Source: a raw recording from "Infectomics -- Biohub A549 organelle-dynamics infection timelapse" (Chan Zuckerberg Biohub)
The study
Live A549 human lung adenocarcinoma cells carrying a fluorescent reporter are imaged over time on Mantis, a label-free and light-sheet microscope, uninfected or infected with Zika or dengue virus (MOI 5). The collection pairs label-free views with an organelle reporter and an infection sensor to follow cell changes during infection.

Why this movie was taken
It is one field of an uninfected control well (B4; no virus or vehicle), for comparison with infected wells. Top: fluorescence, green = G3BP1 (cytosolic; gathers in stress granules), magenta = mCherry viral infection sensor. From general knowledge, not the record, such sensors are anchored in the endoplasmic reticulum and move into the nucleus when cut by the viral protease. Bottom: label-free phase, same field, one plane. 44 frames, 27.6 min apart, 4 to 23.8 h after the plate's other wells were infected; 0.183 µm per pixel. Fluorescence is a projection that may not span the whole cell depth, shown at gamma 0.7 with fixed contrast; the brightest parts can saturate. Bleaching, drift and focus are uncorrected. Fields of one well may overlap. The recording was not chosen for any event.

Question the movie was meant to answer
Without virus, how do G3BP1 distribution, sensor signal and cell shape, number and position behave over about 20 h, and does anything change?

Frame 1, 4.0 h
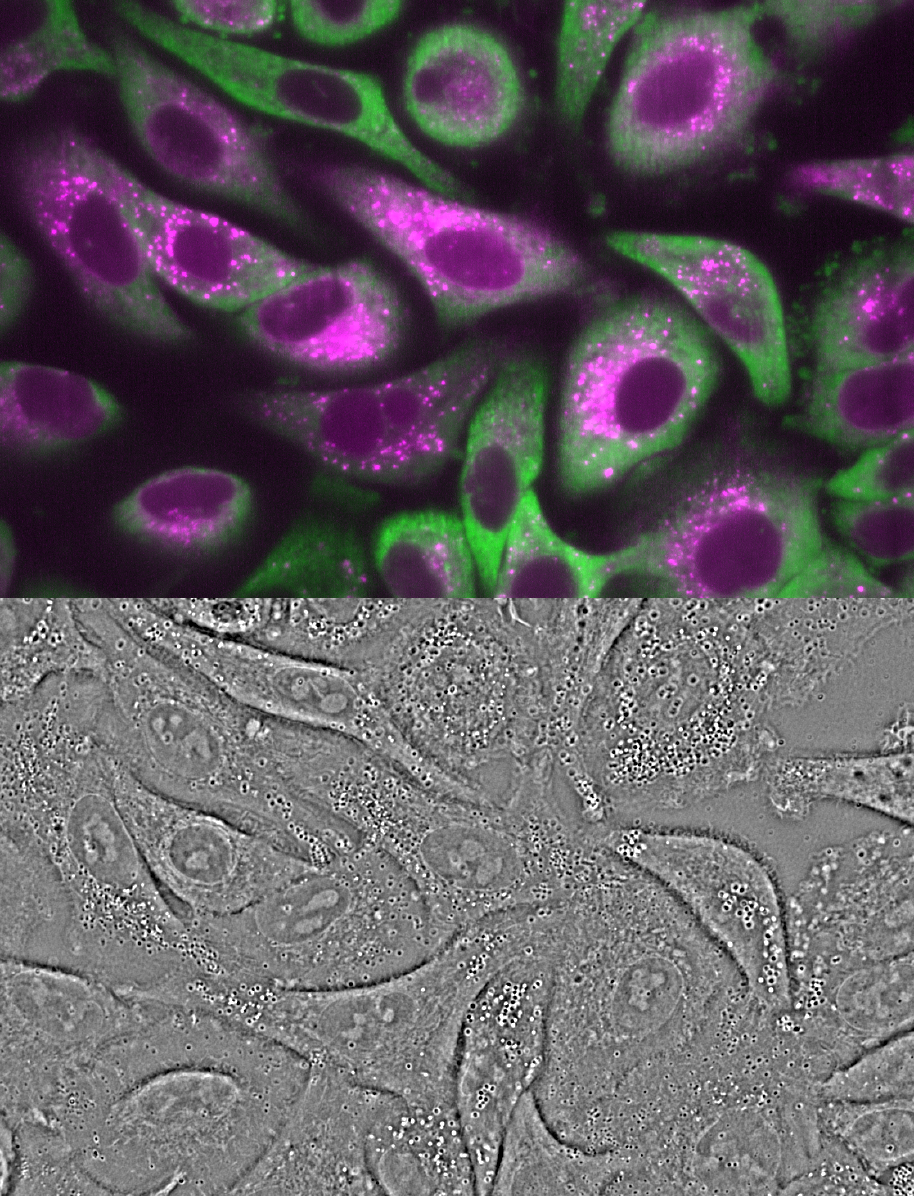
These A549 cells, a tumour line derived from lung epithelium, are living unstressed, and the well sets the baseline against which infection will be judged. G3BP1 is an RNA-binding protein that normally stays dispersed in the cytosol. When translation initiation stalls and mRNA leaves ribosomes, it condenses with that mRNA into stress granules. Here it is smooth and largely excluded from nuclei, with no clear granules, so no stress response is evident. Its level differs strongly between neighbours, probably through unequal reporter expression and cell thickness.

The mCherry sensor should stay on ER membranes unless viral protease cuts it. Yet it gathers in bright perinuclear puncta, and many nuclei already carry a weak, even signal. With no virus present, neither can mean viral cleavage. The puncta may be sensor in lysosomes, where mCherry resists degradation, or aggregates on ER; the nuclear signal may be uncut leakage, basal clipping or out-of-focus light. Infection would have to exceed this background.

Phase shows spread, elongated cells whose thin margins meet or overlap, with open substrate remaining. Nuclei have prominent nucleoli, consistent with active ribosome production, and many cells hold refractile granules, probably lipid droplets or lysosome-related bodies. One central cell has two unequal nuclear lobes or nuclei. No mitosis or death is obvious.

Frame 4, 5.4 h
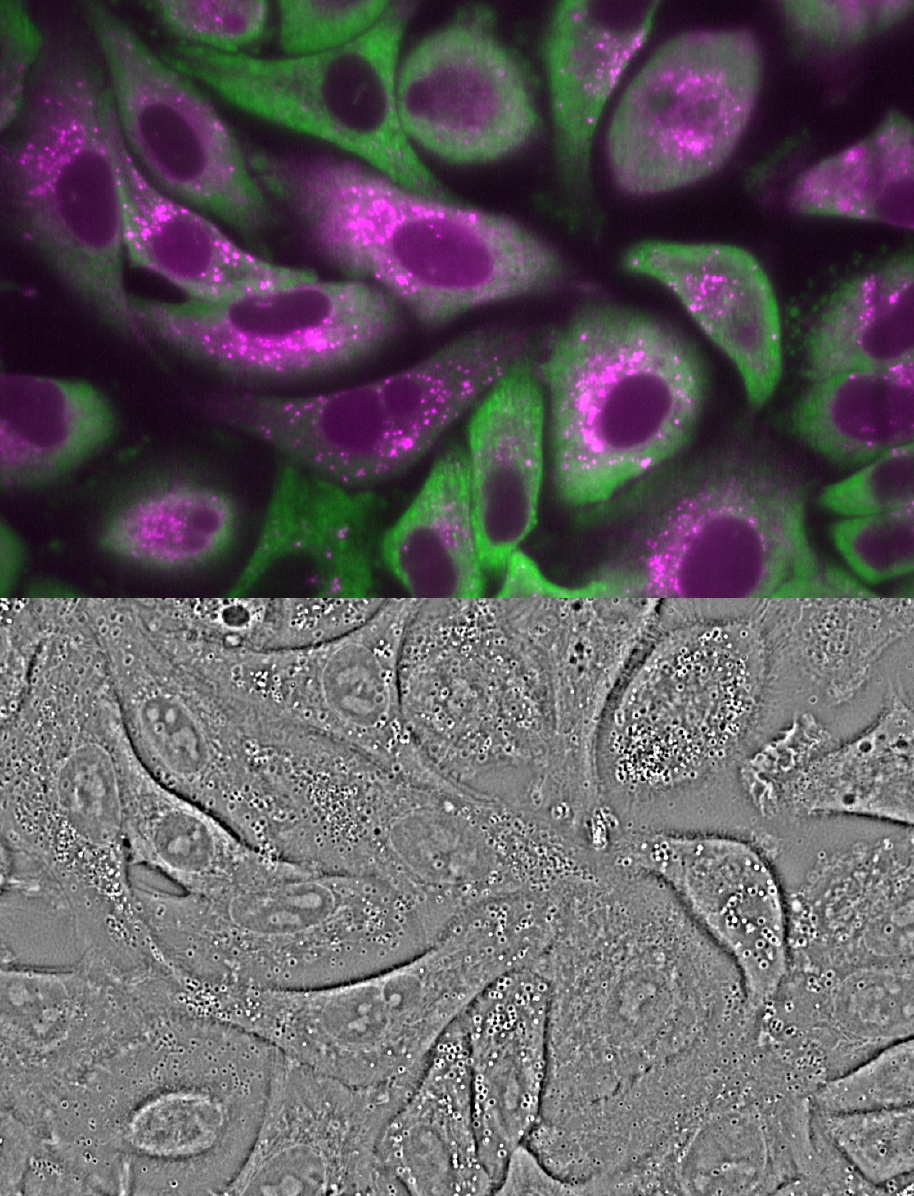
The uninfected cells are remodelling and crawling without any sign of a stress response: G3BP1 stays diffuse in the cytosol with no obvious granules. Near the centre, the cell whose sensor puncta were piled beside its nucleus stretches out, and the puncta spread along the nuclear flank. A lower cell lengthens beside its neighbour, and a small gap opens between cells on the left, as expected when adhesions and actomyosin tension are continually renewed. The two unequal nuclear lobes persist in the central cell.

The most abrupt change is in the large granular cell at upper right. Between 4.9 and 5.4 h it pulls in its broad margin and becomes a compact oval, while its clear nucleus gives way to a mottled centre with sensor puncta. This could be mitotic entry with nuclear envelope breakdown, but no chromosomes are resolved; retraction with puncta lying over the nucleus could look similar. Puncta also come to overlie the nucleus of the lower-left cell. Without virus, such overlap is not sensor cleavage.

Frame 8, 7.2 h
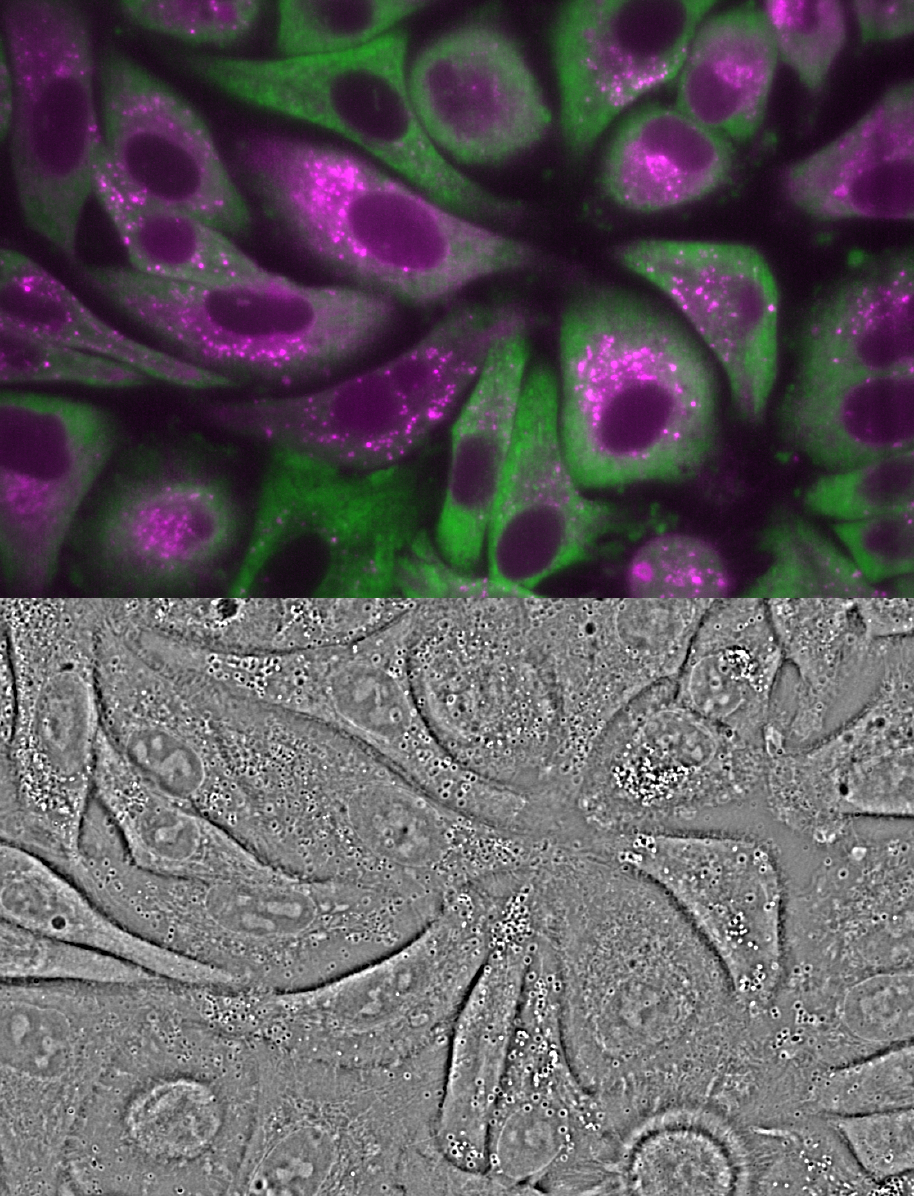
The granular cell at upper right has divided, which settles the earlier doubt: its retraction and lost nuclear outline were mitotic entry. By 5.8 h it is pinched into an hourglass, presumably by an actomyosin ring, with sensor puncta in both halves. By 6.3 h two rounded daughters have formed, and a clear nucleus is returning in the lower one. By 7.2 h both are spreading, with nuclear outlines restored and puncta gathered beside each nucleus, so division shares out these deposits and interphase organisation returns within about an hour and a half.

Between 6.8 and 7.2 h the broad lower-right cell abruptly rounds up, leaving radial fibres attached to the substrate, and its clear nucleus is lost. It is probably entering mitosis too, though detachment before death could start similarly.

Elsewhere, two slender cells crawl in from the left, and the narrow G3BP1-rich pair slide past each other. G3BP1 forms no obvious granules in the spread cells or new daughters, so division and movement proceed here without visible stress-granule assembly.

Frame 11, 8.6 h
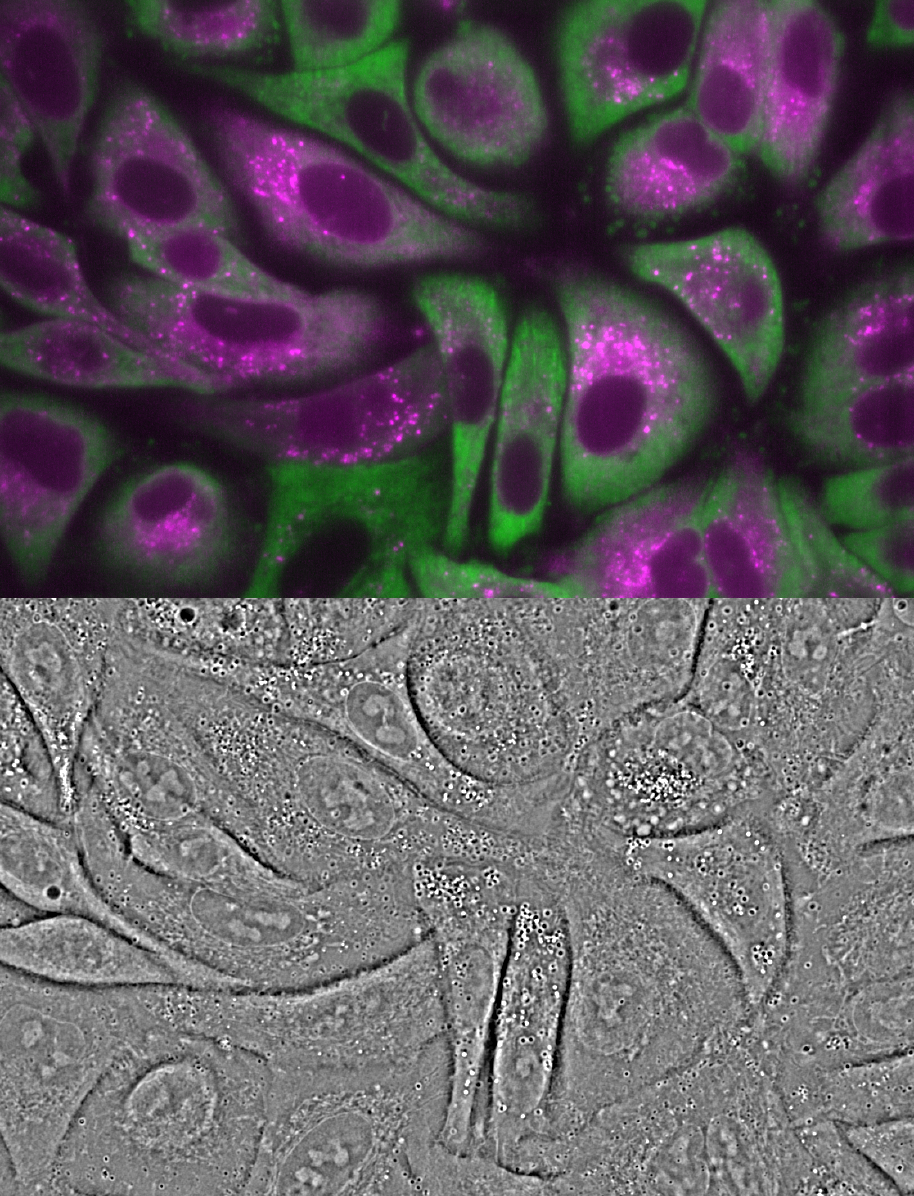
The lower-right cell has completed division, confirming that its rounding at 7.2 h was mitotic. Within one frame interval, two separate daughters replace it, both carrying sensor puncta; furrowing fell between frames. By 8.6 h they have flattened against each other and nuclear outlines have returned, one deeply indented, probably because the envelope is still reshaping after mitosis. The lower granular daughter from the earlier division also has a notched nucleus.

The narrow G3BP1-rich pair keep migrating toward the field's centre. The left cell broadens its leading end and thins its rear, while the right draws in its side protrusions and becomes a spindle, consistent with front protrusion coupled to rear contraction.

In the lower-left cell, puncta that overlay the nucleus shift beside it, so that overlap was reversible positioning rather than nuclear import. G3BP1 stays diffuse in cell bodies; small G3BP1-positive spots bead the granular daughter's periphery, but they look more like blebs or membrane remnants than stress granules.

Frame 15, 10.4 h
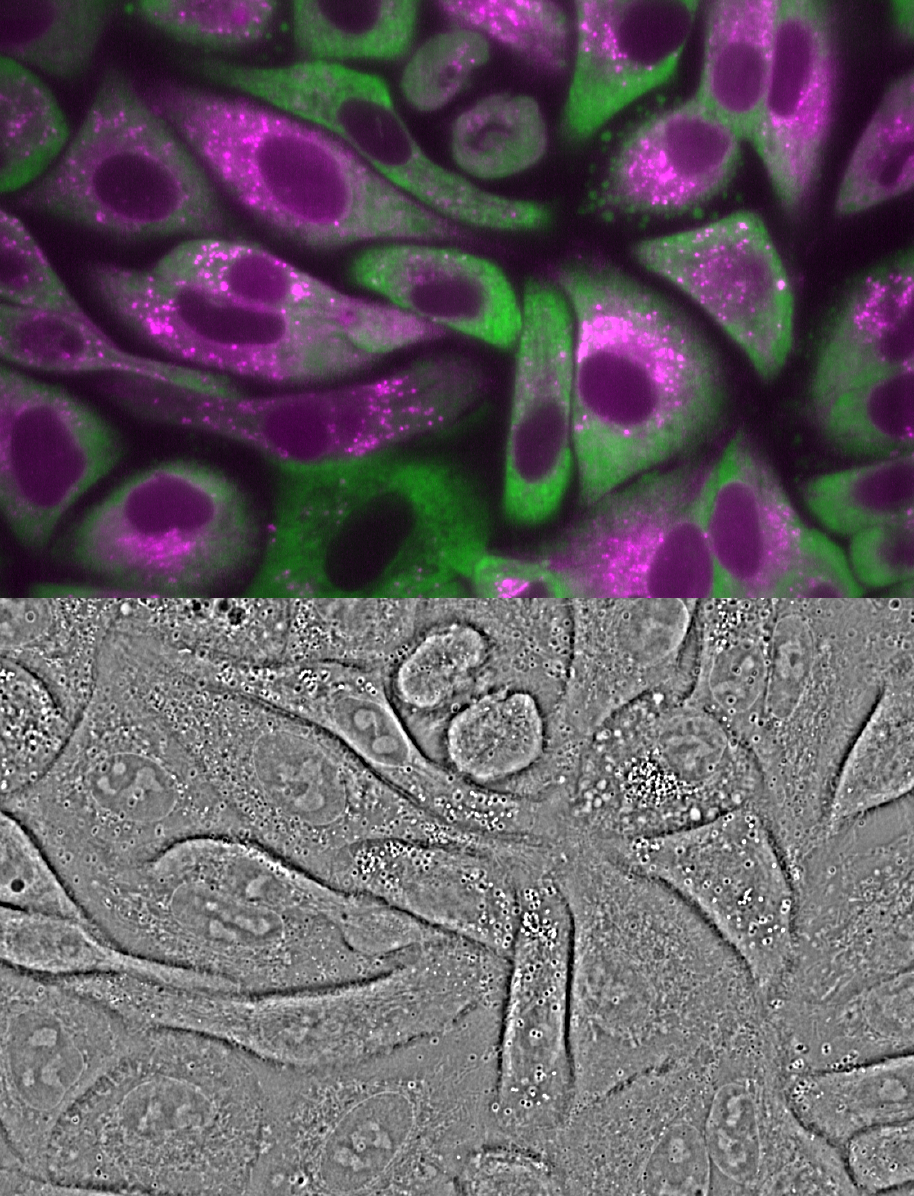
Division continues in this uninfected well. The broad cell at top centre narrows its base through 9.5 h, is a sphere with no nuclear outline by 10.0 h, and is two daughters by 10.4 h. Each daughter excludes reporter from a curved band, probably still-compact chromosomes or a re-forming nucleus. A right-edge cell also rounds at 10.0 h and re-spreads by 10.4 h, and a bottom-edge cell rounds at 10.0 h and then flattens; both are probably dividing, though partly out of view. The earlier daughters' notched nuclei have smoothed, supporting post-mitotic reshaping.

The left G3BP1-rich cell pays out a thin tail, frees it between 9.5 and 10.0 h, and retracts it as the body turns and shortens. Rear adhesions probably gave way under actomyosin tension; its partner remains a spindle. At left, a slender cell slides over its neighbour, its puncta encircling its nucleus.

Sensor briefly fills one upper nucleus at 10.0 h, then clears, more likely a focus effect than import. G3BP1 stays diffuse in cell bodies.

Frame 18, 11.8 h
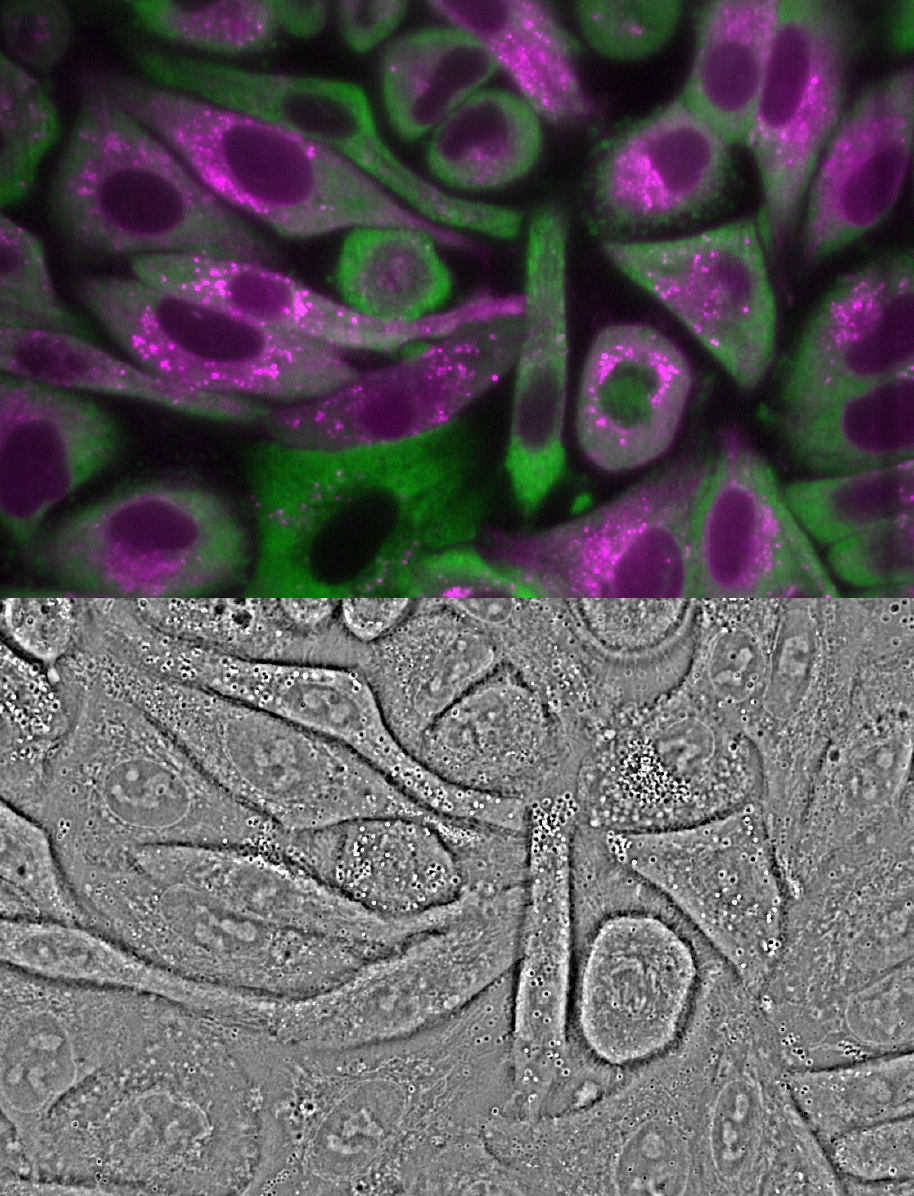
Another cell enters mitosis, and its markers separate in an informative way. The broad central cell still has an intact nucleus at 10.9 h. By 11.4 h it is drawing in its margins and losing its nuclear outline, and by 11.8 h it is a compact oval. G3BP1 now enters a central zone that the sensor avoids, with puncta ringed around it. This fits envelope breakdown admitting cytosolic protein while ER membranes and associated puncta stay outside the forming spindle, so the enrichment is probably not a stress granule.

The left G3BP1-rich cell shortens and rounds too, but sensor specks overlie its centre, so mitosis and a nucleus covered by membrane remain possible. At the top edge, one cell rounds and another is probably dividing.

The 10.4 h daughters flatten against each other and regain nuclei, but these are still indented at 11.8 h, the upper one bean-shaped, so nuclear reshaping after division is not always quick. The right G3BP1-rich spindle stretches upward into open space, its rear tapering to a point, while a sensor-rich process from the left reaches its side.

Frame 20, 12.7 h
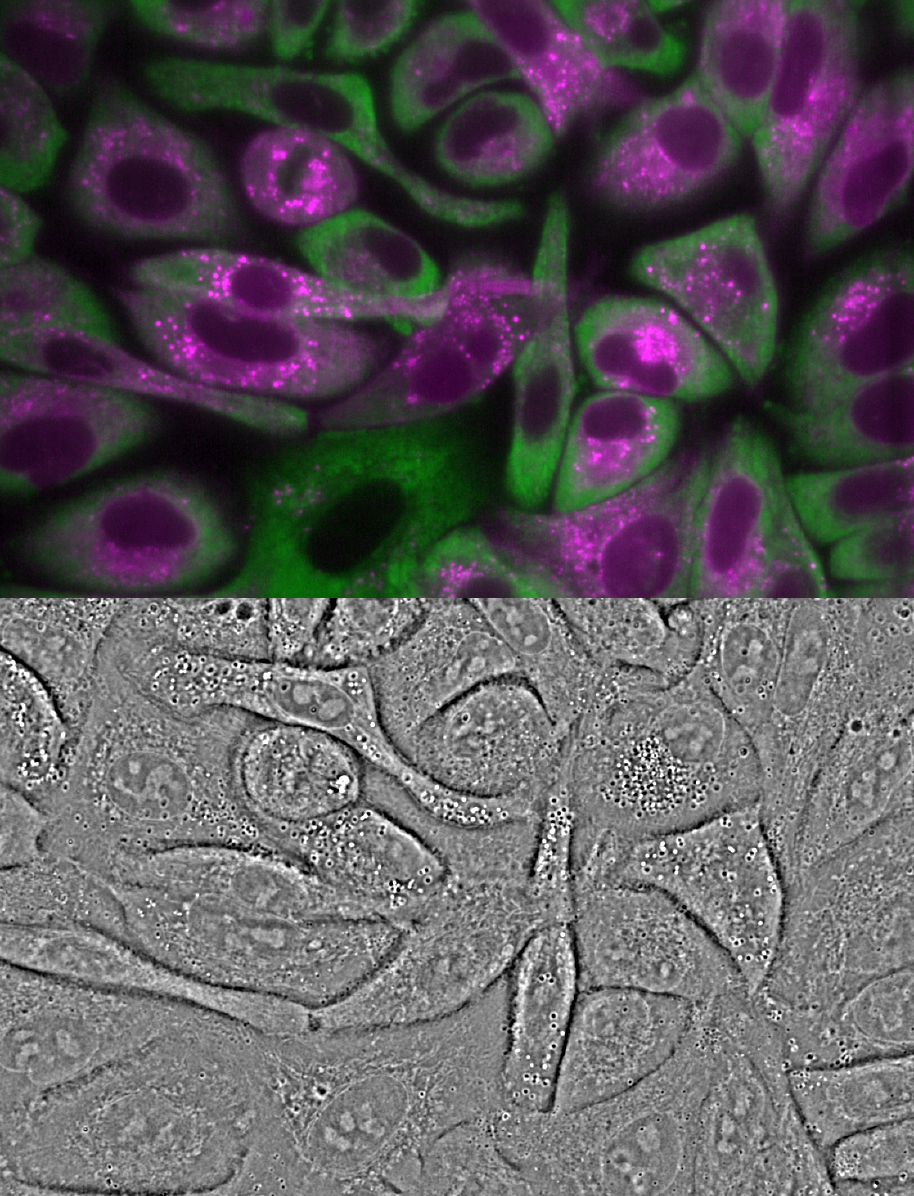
The central cell has completed mitosis. By 12.3 h it is two daughters whose nuclei already exclude G3BP1 again, so the central G3BP1 enrichment at 11.8 h ended with division, as expected for cytosol filling an open spindle region rather than a stress granule. Both daughters inherit sensor puncta, which cluster beside their nuclei as the cells flatten.

The left G3BP1-rich cell did not divide. Its single nucleus gradually clears as the cell elongates again, so its rounding was probably a contracted pause in migration, with sensor-bearing membrane over the nucleus.

The elongated, sensor-rich cell at upper left now enters mitosis. It still has a nucleus at 12.3 h, with puncta drawn in around it, but is a sphere by 12.7 h. Puncta flank a central bar that excludes both markers, probably chromosomes aligned at metaphase.

The right G3BP1-rich spindle thins its upper end and broadens its lower one, perhaps reversing polarity. G3BP1 stays diffuse, with no stress granules evident.

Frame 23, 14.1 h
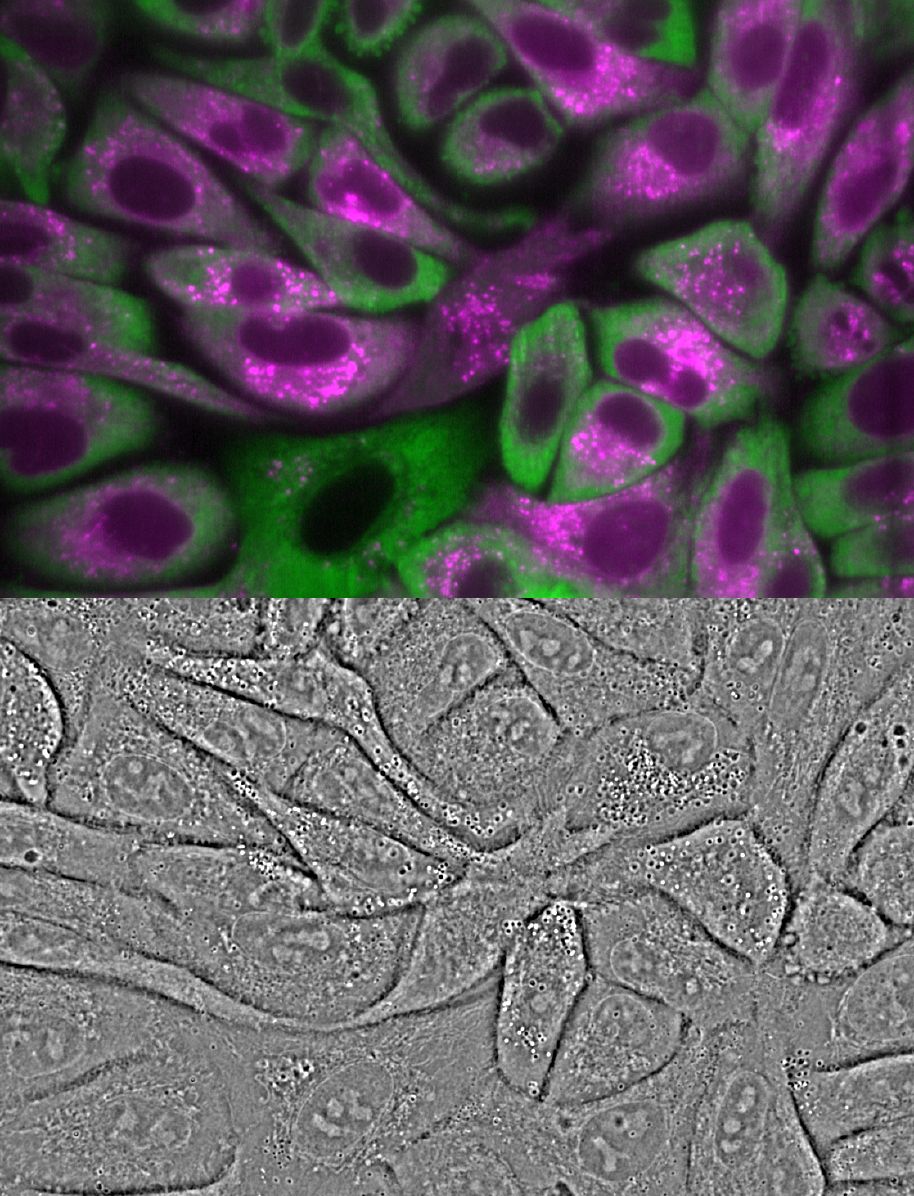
The uninfected population keeps dividing and moving without a visible stress response. The metaphase sphere becomes two daughters by 13.2 h with re-formed but lobed nuclei, supporting the earlier reading of aligned chromosomes. Both inherit sensor puncta and stretch into parallel spindles by 14.1 h. At the right edge, a puncta-rich cell rounds by 13.7 h and is replaced by two small cells, probably new daughters. The upper central daughter from 12.3 h still has two nuclear lobes, and the upper daughter from 10.4 h still has a bean-shaped nucleus, so reshaping is slower here than in earlier siblings.

The central sensor-rich cell is probably entering mitosis while still spread. Both its nuclear lobes are clear at 13.7 h; by 14.1 h they are gone, no nucleoli show in phase, and puncta scatter over the former nuclear space. That fits envelope breakdown before the body rounds, although membrane lying over the nucleus could hide it in part.

The right G3BP1-rich spindle draws its upper extension into a beaded thread, then withdraws it and becomes short and broad. This supports rear release, perhaps with the polarity reversal suspected earlier. The left one now trails a thin tail behind a broad, G3BP1-rich end. G3BP1 remains diffuse.

